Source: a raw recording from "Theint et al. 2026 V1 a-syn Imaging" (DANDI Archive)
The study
Lewy body dementias involve alpha-synuclein aggregates in cortical neurons and impaired visual perception. The authors injected primary visual cortex (V1) of Thy1-jRGECO1a mice with alpha-synuclein pre-formed fibrils, which seed aggregates, or a control solution, and imaged them awake through a cranial window over the following months.

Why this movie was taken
It is one of many recordings, with a black screen or drifting gratings, made to compare neuronal activity between treatments and over time. Here the mouse is awake, head-fixed and facing a black screen, 2 months after injection; the file does not say which injection it got. Two-photon imaging of upper-layer V1 shows jRGECO1a, a red calcium indicator that brightens in neurons and their processes when they fire; it does not report aggregates. Left: fluorescence. Right: same field, rise above each pixel's 30th percentile in this clip (dF/F, black 0% to white +90%); faint flickering grain is photon noise. Pixels 1.1 µm. The clip is a 59.6 s excerpt, 150 frames about 0.4 s apart, each averaging 4 raw frames taken at 10 Hz, so fast events are blurred. Frames were rigidly aligned; motion in depth remains; bleaching is uncorrected. No stimulus events. The clip was not chosen for its content and may be uneventful.

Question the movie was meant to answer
What spontaneous activity do V1 neurons and their processes show without patterned visual stimulation, where and when?

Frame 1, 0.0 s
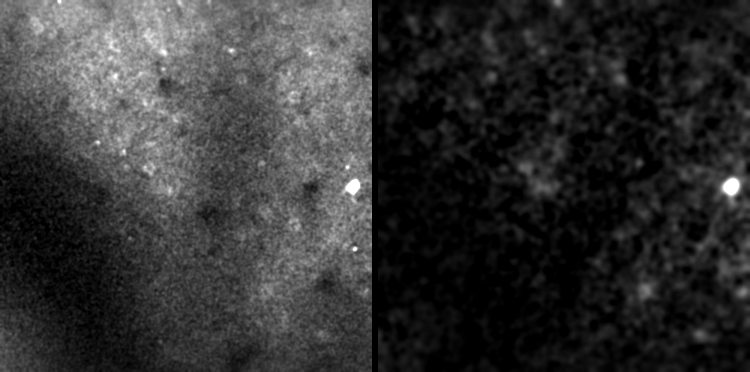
Upper-layer V1 is a dense mesh of pyramidal-cell bodies, dendrites and axons, and here most of it is quiet while one neuron is strongly active. When a Thy1-jRGECO1a neuron spikes, voltage-gated channels admit calcium, which binds the indicator and brightens it within tens of milliseconds; in Thy1-jRGECO1a lines the signal then halves in about 0.11-0.18 s (PMC6181368), so a lasting signal needs repeated spikes. With only a black screen, firing must come mainly from recurrent cortical input and from arousal or movement signals. The study asks whether alpha-synuclein seeding alters such activity, but this mouse's treatment is unknown and aggregates are not visible.

The compact, soma-sized body near the lateral edge of the field exceeds the +90% ceiling, so its calcium is well above its own low level in this clip, probably from a burst already under way. A faint strand runs obliquely below it, possibly its dendrite. Elsewhere, weak patches barely exceed the noise and could be low-level neuropil activity. The mottled resting glow is labelled neuropil with dim ring-like somata; small steady puncta may be indicator accumulated in lysosomes, or lipofuscin. The broad dark band is probably the shadow of a surface vessel, so silence there is uninformative.

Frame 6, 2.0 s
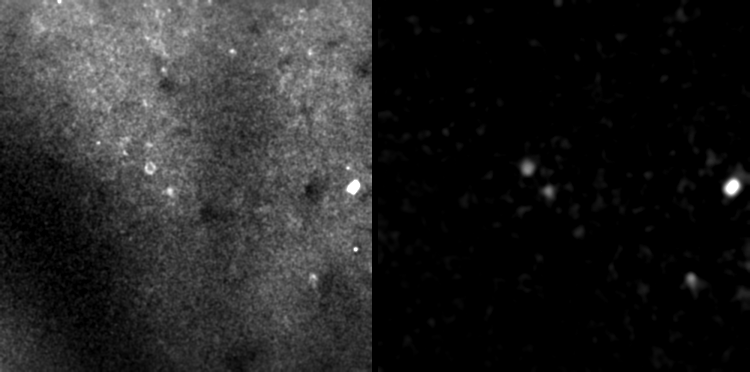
Small groups of neurons join in with brief transients, while the strongly active cell stays above the ceiling for all 2 s. Its calcium is not simply decaying from one short burst: repeated firing probably sustains it, though unusually prolonged elevation in a stressed cell would look the same. The faint strand beneath it does not persist, so calling it a dendrite now looks doubtful.

Two neighbouring somata beside the vessel shadow and a third, distant one brighten at about 0.4 s, dim, then peak together at 1.6 s and are fading by 2.0 s, consistent with a few spikes followed by calcium clearance. Shared recurrent or arousal-related input could synchronise them, but the ring of one cell also sharpens as it brightens, so tissue moving in depth may contribute.

Weak signal across the mesh, strongest around 1.2 s, collapses by 2.0 s. Synchronous neuropil activity probably subsided, since this indicator is fast enough to lose its signal within one frame; a small depth shift at the same moment may add to the drop.

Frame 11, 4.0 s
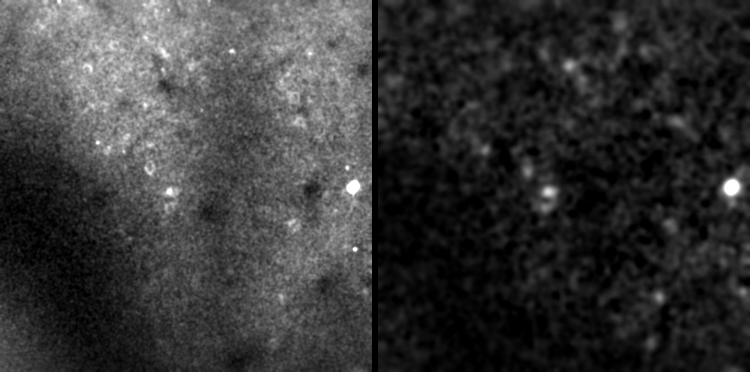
The local network passes through a lull and then becomes active again, with different neurons leading. By 2.8 s the three earlier transients have mostly faded and the mesh is nearly silent, as expected when spiking stops and calcium is pumped out. A neuron between the vessel shadow and the lateral edge, modestly raised at 1.2 s and silent at 2.0 s, then rises again from 2.8 s, peaks near 3.6 s and is dimming by 4.0 s. Its build-up over two or three frames suggests several spikes.

One of the pair beside the vessel shadow climbs again to 4.0 s, alongside a ring just below it, as weak signal spreads through the mesh and a few scattered somata appear. Shared recurrent or arousal-related input probably recruits them. The staggered peaks argue against one depth shift explaining everything, although motion could still contribute to the field-wide rise.

The persistently active cell dims and looks hollow at 2.4 s, then refills: renewed firing is possible, but so is a brief focus change, since the whole field was dimmest then.

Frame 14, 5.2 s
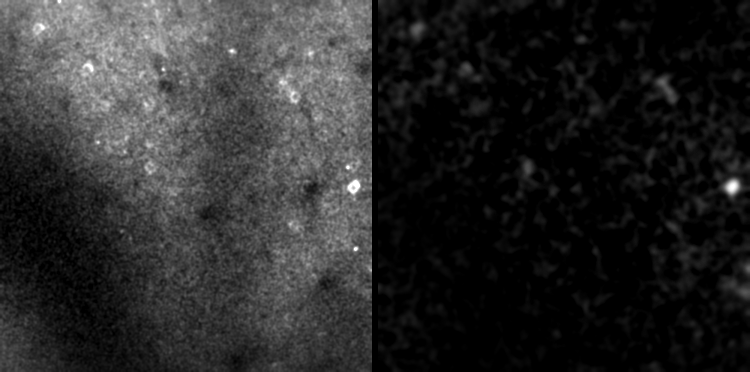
The local network slides back into a lull within about a second, probably because spiking stops in cells and processes alike. Beside the vessel shadow, the upper soma loses most of its signal by 4.4 s while the ring below fades more gradually and is gone by 5.2 s. Calcium clearance fits both: in Thy1-jRGECO1a lines the signal halves in 0.11-0.18 s (PMC6181368), so the upper cell can darken within one frame of its last spikes, whereas the lower one probably fires a little longer.

Between the vessel shadow and the lateral edge, farther up, another soma brightens to a modest peak at 4.8 s, then dims to a ring by 5.2 s with a fainter body beside it. A few spikes are plausible.

By 5.2 s the weak mesh signal collapses across the field, and the persistently active neuron dims and looks hollow. Resting cells across the field keep the same optical sections through this drop, so synchronous input to the mesh has more likely subsided than the tissue moved in depth. The hollow centre is the indicator-poor nucleus, which shows once the surrounding cytoplasm no longer saturates. The cell's calcium nevertheless still appears high.

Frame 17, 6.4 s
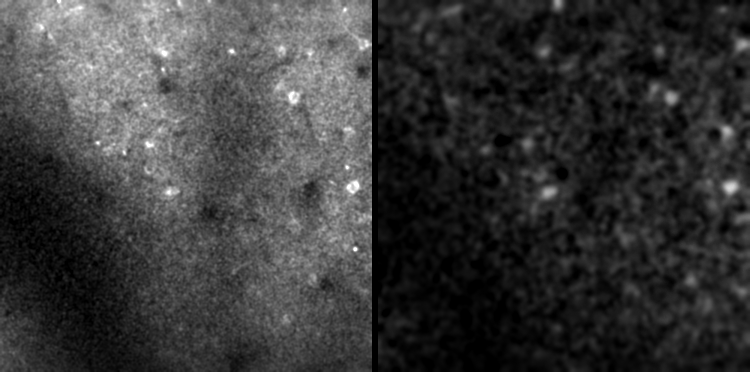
The local network is leaving its lull, with weak signal returning across the mesh by 6.0 s and a new set of scattered somata brightening. One soma high between the vessel shadow and the lateral edge peaks at 6.0 s and is fading by 6.4 s. A cell beside the shadow builds over both frames, and the soma that had peaked at 4.8 s and dimmed to a ring now fills in again. Brief spiking explains these staggered rises, with two separate short bursts in the last cell.

Rings high on the far side of the field, raised at 5.2-5.6 s, fade as new bodies appear, which fits activity passing between cells. Small spots drop below their surroundings beside some brightening ones, so local tissue displacement may distort the weakest signals, but resting structure across the field changes little and a shift of the whole plane is not needed.

The persistently active neuron falls below the ceiling and looks lobed at 6.0 s while the mesh brightens. Its dimming is therefore not tied to network lulls; slower firing with calcium clearance could explain it.

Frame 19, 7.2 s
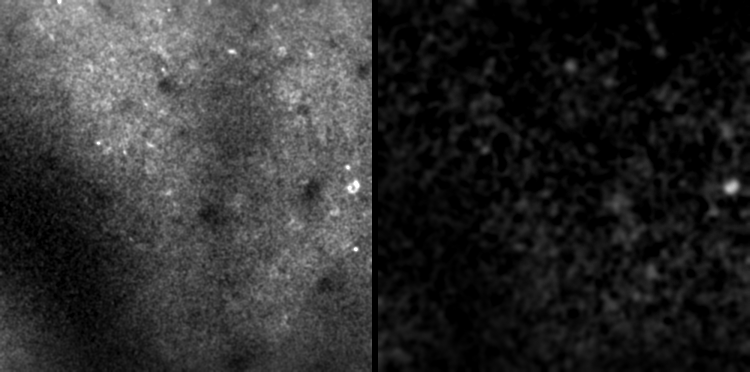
The recovery does not last: within 0.8 s the local network looks nearly silent again, probably because synchronous input stops and calcium is cleared quickly. The soma high between the vessel shadow and the lateral edge fades at 6.8 s, as does the lower cell beside the shadow, as expected after a few spikes. As they fade, another soma farther up beside the shadow peaks, and a mid-field cell brightens weakly. Each lasts only about one frame, so these bursts were brief.

By 7.2 s the mesh signal collapses, and the upper soma's ring sinks toward the background. The thin dark streak beside it, probably a capillary or unlabelled process, was already visible at 6.4 s, and resting cells elsewhere change little. Falling calcium in the cell and the surrounding neuropil is therefore a simpler reading than a move to another plane, though a slow drift in depth may be present.

The persistently active neuron returns close to the ceiling at 6.8 s, then dims to roughly two-thirds of that and looks hollow. Renewed spiking could explain its rebound; its calcium remains high.

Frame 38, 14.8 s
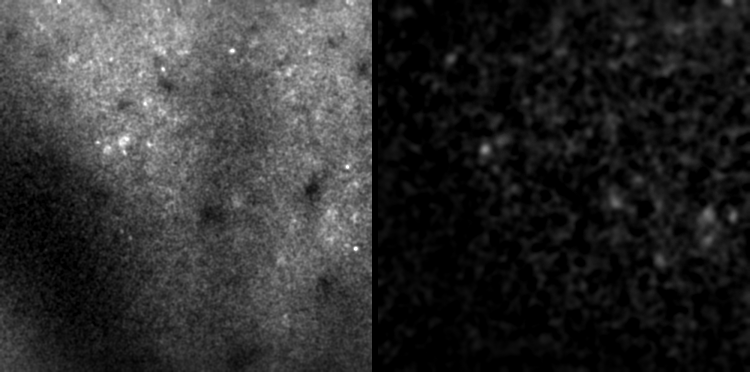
The persistently active neuron finally ends its long calcium elevation, in two steps, and activity passes to other cells. Its signal falls below +20% at 8.0 s, rebounds to about +70% at 8.8 s and is near background by 10.0 s, which fits one last burst followed by calcium extrusion. The ring of its soma stays in section as it dims, so the decline is mostly calcium, although the tissue is drifting slowly in depth over these seconds. Recovery also argues against a permanently calcium-overloaded cell, though not against abnormal excitability.

Across the field, one soma is bright at 8.4 s and a different one, higher up, at 9.6 s; both bursts last no more than about two frames. Beside the vessel shadow, a new pair of neighbours appears by 11.2 s, about three cell diameters from the pair active at 1.6 s. One belongs to a resting-bright cluster that was out of the plane earlier, so drift probably helps reveal it. It is stronger at 12.4 s, when a third neighbour joins; all three fade by 13.6 s, then the other member leads at 14.8 s. The changing leader argues against focus alone. Near the formerly active neuron, a small body flashes at 14.0 s and a strand joins it to a neighbour at 14.4 s, possibly a process.

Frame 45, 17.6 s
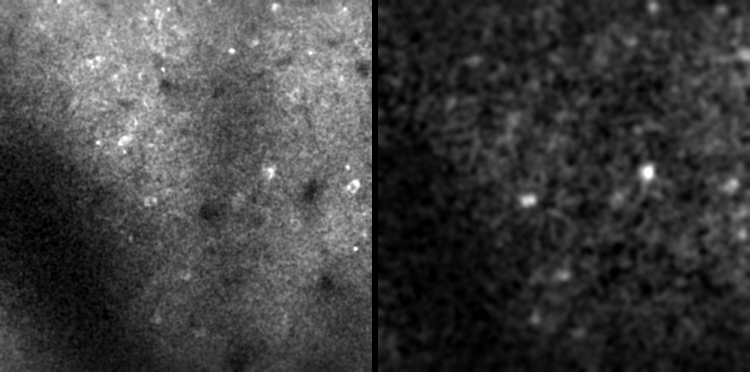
The local network first falls nearly silent, then several neurons and the mesh around them activate almost together. Beside the vessel shadow, the pair's lead passes to its other member by 15.2 s and both are faint by 16.0 s, consistent with calcium clearance after brief firing. A loop of signal near the formerly active neuron at 15.2 s is too wide for one soma; it is complete in only one frame while a nearby dark gap changes shape, so tissue motion may explain it, though active processes around the gap are possible.

Apart from a small cell at the lateral edge around 16.8 s, little happens until 17.6 s, when one neuron between the shadow and that edge jumps past the ceiling. Another soma beside the shadow and several scattered cells brighten with it, including the formerly active neuron, to about +55%, as does neuropil across the field. Shared recurrent input or an arousal- or movement-related signal would recruit cells this far apart. The resting-bright cluster beside the shadow stays in section, which argues against a large depth shift, but newly sharp rings mean motion could contribute to the weakest cells.

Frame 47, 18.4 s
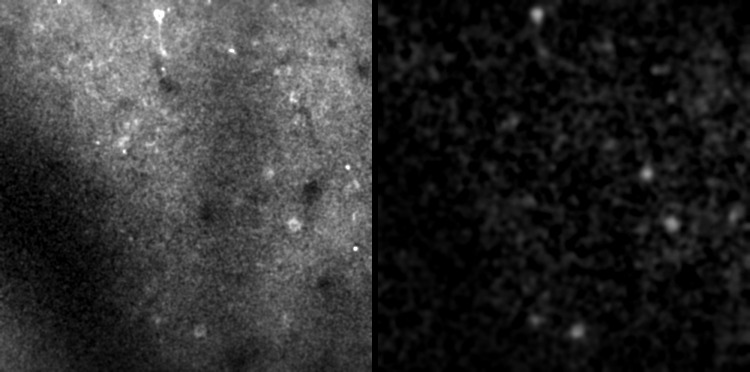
The shared activation breaks up within 0.8 s, with early neurons fading while others rise. The neuron between the vessel shadow and the lateral edge stays near the ceiling at 18.0 s, then drops to about half, consistent with calcium clearance after a short burst. The soma beside the shadow weakens sooner and is almost gone by 18.4 s, as neuropil activity collapses; a ring near the lateral edge dims as the formerly active neuron loses its signal again.

Two later cells suggest staggered recruitment: one just below the first neuron strengthens through 18.4 s, and one low in the field peaks at 18.0 s and holds most of its signal. At the upper border, a triangular soma brightens at 18.0 s together with a slender process that runs some tens of micrometres from it into the field, and both remain at 18.4 s. Calcium rising in a pyramidal soma and its dendrite is the best reading. The process persisting while the soma begins to dim would fit slower clearance there or a slight change in section, but resting structure across the field shows no shift large enough to account for the whole event.

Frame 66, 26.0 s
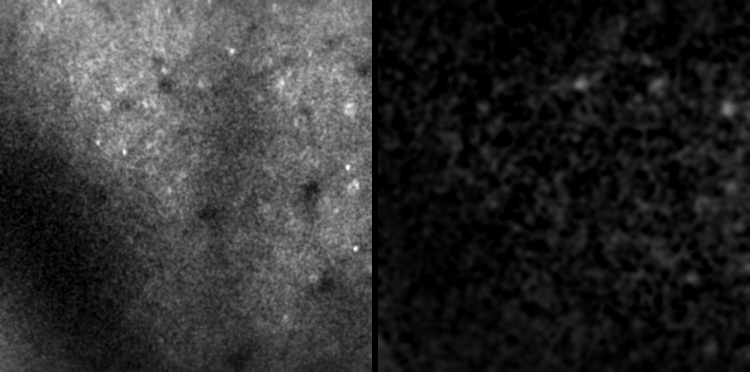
The network alternates between near silence and brief, sparse activity, with no neuron visibly resuming the long calcium elevation seen earlier. The two later cells from the shared activation have lost most of their signal by 19.6 s, as calcium clearance predicts. The one below the first neuron then fires again at 20.0-20.4 s, reaching about +70%, while a body cut by the upper border passes the ceiling; it alone stays clearly raised at 20.8 s. At 22.4 s weak neuropil signal returns as a compact group high between the vessel shadow and the lateral edge brightens, peaking at 22.8 s, with cells beside the shadow and low in the field. Shared recurrent or arousal-related input would fit. All are faint by 23.6 s, and different somata lead at 26.0 s.

The body at the border sits about one soma diameter from the one with the process at 18.0 s, while its surroundings have not moved, so it is probably a second cell. Tissue motion limits the end of the interval: a resting-bright cluster beside the shadow vanishes by 26.0 s as rings sharpen near the lateral edge, so some of the latest activations may be refocused cells rather than firing.

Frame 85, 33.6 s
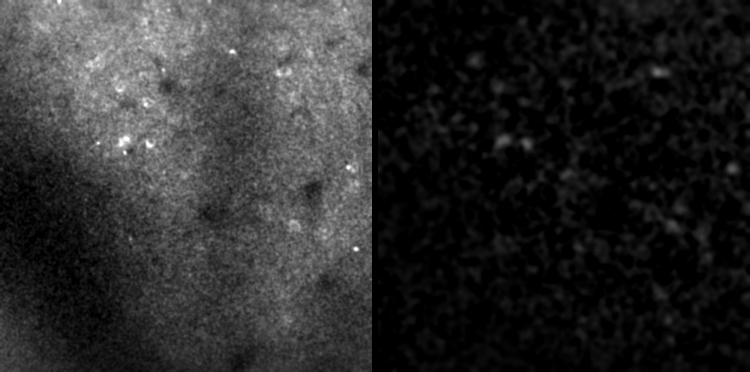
The local network keeps producing brief, scattered activations whose lead passes from neuron to neuron, with no prolonged burst. The neuron that was persistently active early gives one short rise to about +57% at 26.4 s. A neuron high between the vessel shadow and the lateral edge brightens at 27.2 s, loses its signal, then fires more strongly, to about +85%, at 33.2 s and is already clearing at 33.6 s, consistent with two separate bursts. Two cells low and below mid-field peak at 27.6 and 28.0 s, and one in the far corner above the shadow at 28.4 s. A soma beside the shadow, a faint ring at 27.2 s, fills in at 30.0 s and again at 31.2-31.6 s; by 32.4 s almost the whole field is quiet.

Two neighbours beside the shadow brighten weakly together at 33.6 s: one in the resting-bright cluster, the other not its partner of 11-15 s. Focus still matters: the cluster disappears at 26.0 and 28.4 s while a lateral-edge soma brightens, as if the plane returned to one depth. That soma also peaks at 32.0 s, at about +73% with the cluster present, so that event is genuine firing.

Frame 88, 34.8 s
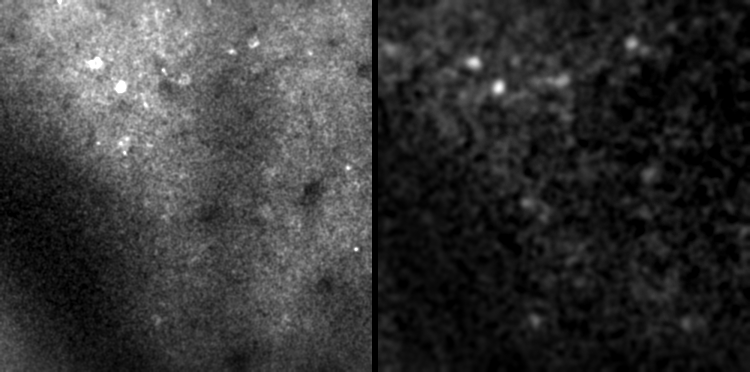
The local network leaves its lull again: one neuron leads, and within about 0.8 s several others join it. The two somata beside the vessel shadow have lost most of their signal by 34.0 s, when a soma just above them, a resting ring at 33.6 s, fills in brightly. That soma dims to a ring at 34.4 s, then refills more strongly at 34.8 s. Two short bursts with partial calcium clearance between them would explain this; the ring reflects its indicator-poor nucleus.

A cell in the far corner above the shadow peaks at 34.4 s and is fading as the leader's upper neighbour, a ring farther toward mid-field and a distant upper soma brighten together at 34.8 s. Neuropil near these cells also rises, so shared recurrent or arousal-related input is plausible. The resting-bright cluster beside the shadow stays in section throughout, so these rises are more likely firing than refocusing, although rings on the far side that fade at 34.0 s leave some doubt about the weakest ones.

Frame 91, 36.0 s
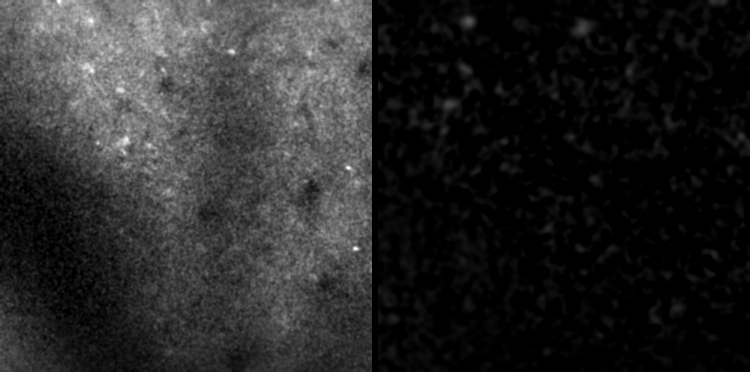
The shared activation breaks up within 0.4 s, activity passes briefly to other structures, and by 36.0 s the network is nearly silent. The leading soma falls from about +80% to +14% by 35.2 s and its upper neighbour dims to a ring. Calcium extrusion is enough to explain this, because in Thy1-jRGECO1a lines the signal halves in 0.11-0.18 s (PMC6181368). The distant upper soma instead keeps rising to 35.2 s while the mesh weakens, which suggests later or longer firing in that cell; it has mostly faded by 35.6 s.

At 35.6 s two closely spaced bodies nearer the vessel shadow flash on, with elongated patches toward mid-field. Local spiking with signal in neighbouring processes is possible, but the resting-bright cluster beside the shadow largely disappears in that frame and returns at 36.0 s, when the two bodies are gone. They may therefore have entered focus only briefly. The final field-wide drop is within the speed of calcium clearance and needs no further explanation.

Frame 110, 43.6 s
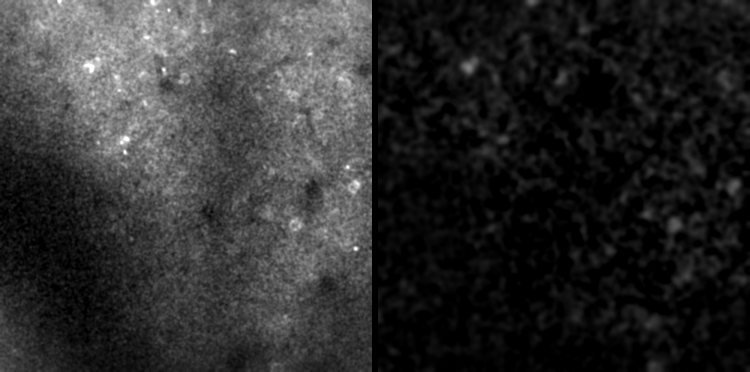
The local network leaves its lull for several seconds of activity that passes between groups of neurons, falls nearly silent, then gives one strong burst. By 37.2 s a soma in the far corner above the vessel shadow brightens with two beside the shadow and a touching pair on the opposite side. At 38.4 s these have faded and others lead, mainly between mid-field and the edge away from the shadow, with weak neuropil signal across the field. A soma near the upper border leads at 39.6 s, and by 40.0 s the remaining activity is mostly near the shadow and above mid-field. Shared recurrent or arousal-related input probably recruits them, with short bursts ending as calcium is cleared.

Focus confounds membership: the resting-bright cluster beside the shadow is missing at 37.2 and 42.0-42.4 s. One nearby ring is bright around both times, but it is also bright at 36.4 s with the cluster present, so some of its signal is firing.

At 42.8 s the soma toward mid-field that joined in at 34.8 s passes the ceiling, with a faint strand above it that could be its dendrite, and clears over 0.8 s. By 43.6 s weak neuropil signal and a few somata remain.

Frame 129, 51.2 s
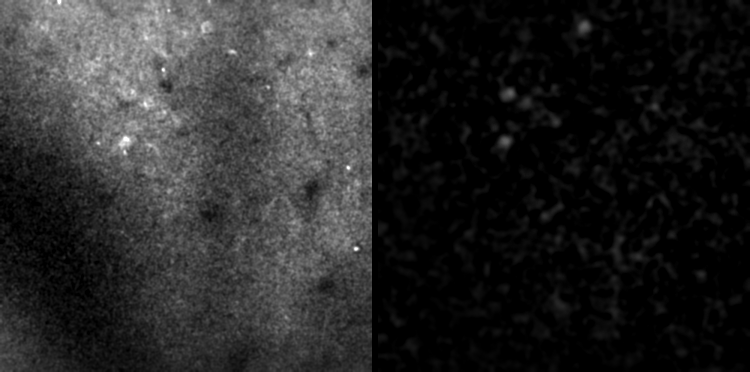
The local network does not build on its weak activation: it is almost silent by 46.0 s, then returns to short episodes led by different neurons. At 47.6 s several somata above the vessel shadow and the neuropil around them brighten together with a mid-field cell, the one that passed the ceiling at 17.6 s; little is left by 48.0 s. Shared input with fast calcium clearance fits. One soma high on the side away from the shadow nearly reaches the ceiling at 48.8 s and is back near baseline at 49.2 s, consistent with a short burst. A soma above the shadow follows at 49.6 s, and another at 50.8 s. A patch wider than one soma appears just below the 48.8 s cell around 50.0 s; local recruitment of cells and processes is possible, but rings sharpen there too, so a depth shift may contribute.

Focus changes probably also explain why the resting-bright cluster beside the shadow weakens at 46.0 s and later returns. A soma near the upper border recurs from 46.0 s, and at 51.2 s two cells beside the shadow are also bright. Intermittent firing is plausible. Much of this activity is local rather than a field-wide event.

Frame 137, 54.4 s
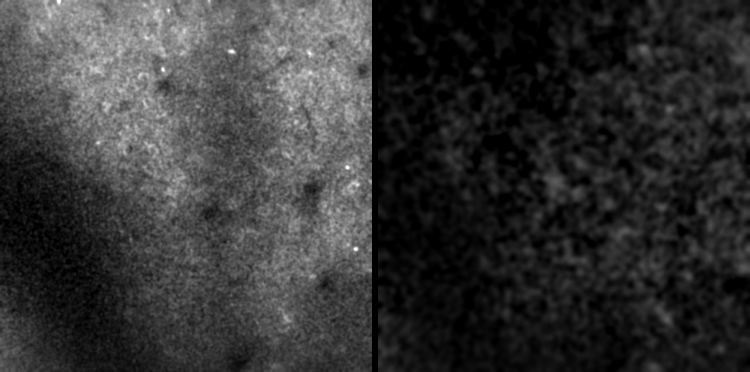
The local network passes activity between single neurons, falls nearly silent, then shows a diffuse rise across the mesh with few distinct somata. The soma near the upper border peaks at 51.6 s and is gone by 52.4 s, when a different body right at that border leads. By 53.2 s the main signal is in a soma high above the vessel shadow. Brief bursts and calcium clearance fit this sequence. In the lull at 54.0 s only two small adjacent bodies by the edge away from the shadow stand out, possibly including the formerly active neuron.

By 54.4 s weak signal covers mid-field and the side away from the shadow. Synchronous input to dendrites and axons, perhaps linked to arousal or movement, is the likely cause. The tissue has moved in depth, because the resting-bright cluster beside the shadow disappears and rings are lost, but it did so by 54.0 s, before the rise, and the section hardly changes between 54.0 and 54.4 s. The steady puncta do not brighten in proportion to the mesh, so the rise is not a change in illumination either.

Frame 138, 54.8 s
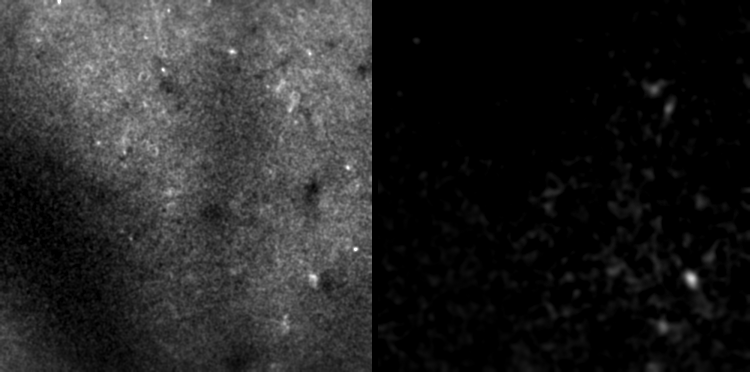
The diffuse rise across the mesh does not last: within 0.4 s it collapses over most of the field, leaving a few discrete cells and a weak residue toward the lower part. Synchronous calcium in dendrites and axons can be cleared this fast, since in Thy1-jRGECO1a lines the signal halves in 0.11-0.18 s (PMC6181368). Some somatic rings stand out better as the mesh around them dims, but the resting-bright cluster beside the vessel shadow is still missing, so the plane has not returned to its earlier depth and the collapse does not depend on such a return.

The strongest signal is now a compact soma low on the side away from the shadow, beside a dark gap, in the same place as the distant soma active at 1.6 s. It was weak at 54.4 s and now reaches about +60%, so a brief burst is likely. A weaker body below it was already faintly visible. Two adjacent cells higher up, one elongated, brighten modestly; their firing is less certain.

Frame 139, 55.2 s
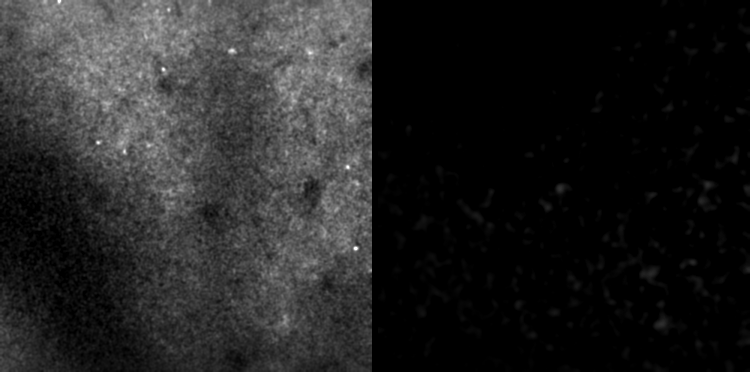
The local network falls nearly silent again, with firing stopping in its last active cells while the imaged section stays much the same. The compact soma low on the side away from the vessel shadow loses essentially all its signal within 0.4 s. In Thy1-jRGECO1a lines the signal halves in 0.11-0.18 s (PMC6181368), so a brief burst early in the previous frame could clear almost completely by now; the one-frame flash remains compatible with firing. The two adjacent cells higher up also vanish. The resting-bright cluster beside the shadow is missing in both frames, and several puncta and the larger dark gaps stay in place, so no new depth shift is needed.

The weaker body below the soma dims but remains faintly visible, which fits modest calcium elevation being cleared. The other faint patches barely exceed photon noise, so they do not show a new group of neurons being recruited.

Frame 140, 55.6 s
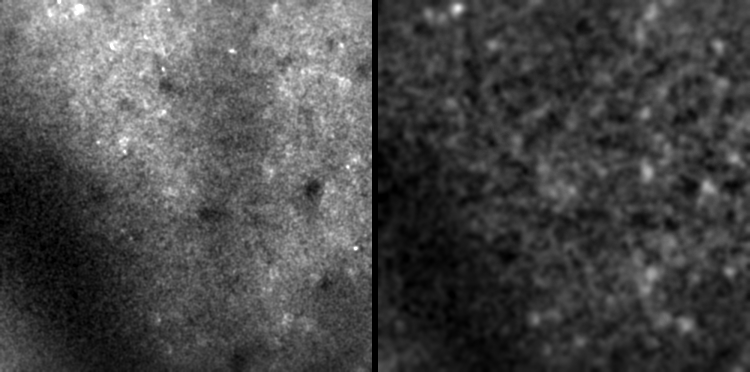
The mesh of dendrites and axons brightens across almost the whole field within 0.4 s, by about a third, the largest such rise of the clip so far. Synchronous recurrent or arousal-related input raising calcium in many processes at once is the best reading. The resting-bright cluster beside the vessel shadow is only partly visible and the section is close to that of the silent frame before, so refocusing can supply only a small part; the steady puncta do not gain contrast with the mesh, so illumination did not simply increase.

Only a few cells stand above this raised background. The strongest is a compact body near the upper border on the shadow side, where brief spiking is plausible. The mid-field neuron that passed the ceiling at 17.6 s rises again, and a soma beside a dark gap toward the lateral edge grows from a patch already faintly visible at 55.2 s. Small bodies low in the field also strengthen. Cells and mesh rising together suggest a network-wide input, although the modest excess of most cells over the mesh makes individual bursts uncertain.

